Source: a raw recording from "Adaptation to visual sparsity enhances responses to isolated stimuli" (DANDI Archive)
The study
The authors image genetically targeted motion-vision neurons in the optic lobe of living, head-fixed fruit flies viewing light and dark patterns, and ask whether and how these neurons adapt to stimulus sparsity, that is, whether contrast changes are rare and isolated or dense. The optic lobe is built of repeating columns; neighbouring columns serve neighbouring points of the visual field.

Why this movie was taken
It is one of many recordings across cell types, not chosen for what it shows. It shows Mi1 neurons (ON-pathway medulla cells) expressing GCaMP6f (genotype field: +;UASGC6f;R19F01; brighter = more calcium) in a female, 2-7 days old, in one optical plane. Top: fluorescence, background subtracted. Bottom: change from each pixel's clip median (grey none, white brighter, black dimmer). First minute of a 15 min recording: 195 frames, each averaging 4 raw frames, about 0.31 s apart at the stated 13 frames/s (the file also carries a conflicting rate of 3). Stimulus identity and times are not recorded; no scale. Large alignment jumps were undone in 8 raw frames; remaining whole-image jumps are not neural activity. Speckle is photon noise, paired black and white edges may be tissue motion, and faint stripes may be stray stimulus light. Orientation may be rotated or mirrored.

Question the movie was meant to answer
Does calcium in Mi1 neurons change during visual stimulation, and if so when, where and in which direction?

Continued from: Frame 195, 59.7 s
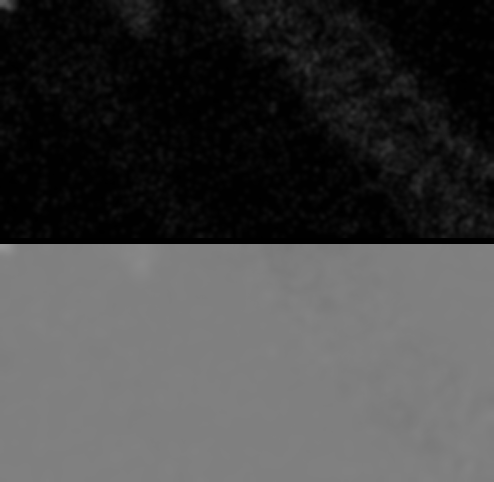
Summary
Mi1 neurons form a retinotopic sheet. From other work, light hyperpolarizes L1, reducing its glutamate release; this helps free Mi1 from chloride-channel inhibition, with GABA-gated channels also involved (PMC6845231), and Mi1 then excites T4. Here Mi1 calcium starts low and rises across nearly all visible columns by 4.6 s, the first of seven responses about 2.1 s apart, the last near 16.9 s, with each fall taking a second or more. The first spreads over about 0.4 s from the strongest cluster's end; the later six are shared to within about 0.1 s. The beat is gone by 19.4 s.

After a quiet spell, calcium rises along the sheet in four episodes, from about 25.5, 37.8, 45.8 and 54.5 s. Each first front runs from the leading end to the cluster, in about 0.5-0.8 s, except in the third, where it takes only 0.1-0.2 s. The leading end rises again at about 40.0 and 57.5 s, and weakly at 48.3 s. Rest separates the episodes, and calcium is near rest at 59.7 s. Both arbor margins act together, probably because the same columnar cells supply both. The likeliest drives are repeated wide-field brightening, then moving bright features. All times assume 13 frames/s.

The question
The movie answers much of it. Mi1 calcium clearly changes, and the main responses are increases: compare rest at 0.0 s with activity at 16.9 and 46.8 s. Dips slightly below the median are not good evidence of extra inhibition, because the median includes active periods. Nearly all visible columns share the early responses; later, the leading end precedes the cluster (25.8-27.1, 38.2-38.8 and 54.5-55.7 s). A second fly's Mi1 recording from the start of its session shows the same seven peaks to within a frame, the same silences, and four later responses at similar but not identical times, as expected if its columns view other places. Spontaneous activity is therefore very unlikely. With no stimulus record, light versus dark, response delay and stimulus form remain unresolved. Early peaks show no obvious weakening, but adaptation to sparsity cannot be judged.

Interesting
First, the two strong second rises run in opposite orders: back toward the leading end near 39.4-40.0 s, forward from it at 57.1-57.4 s, and neither drives the cluster to a second full response. Reversed motion in one and a second feature in the other could explain this. I am confident of the second rises, moderately of their order, unsure of the cause. Single-bar stimuli with logged times, with and without L1 silenced, would test this.

Second, only the first of the seven responses is clearly staggered (4.3-4.9 s), starting beyond the cluster and ending at the opposite end. The second fly lacks this, so it may reflect where the brightening began in this fly's view. Confidence is moderate. Uniform flashes with receptive-field mapping would test it.

Third, a rounded patch near the leading end brightens strongly near 27.4, 40.3 and 57.5 s but barely with the first fronts at 38.2 and 55.1 s, and dims slowly. It could belong to columns that mainly the second features reach, or to a compartment with slower clearance. Confidence is low, since focus shifts; another patch at the edge of the imaged area flickers about every 1.2 s with tissue movement and should not be read as calcium. Volumetric imaging of sparsely labelled Mi1 cells would decide.

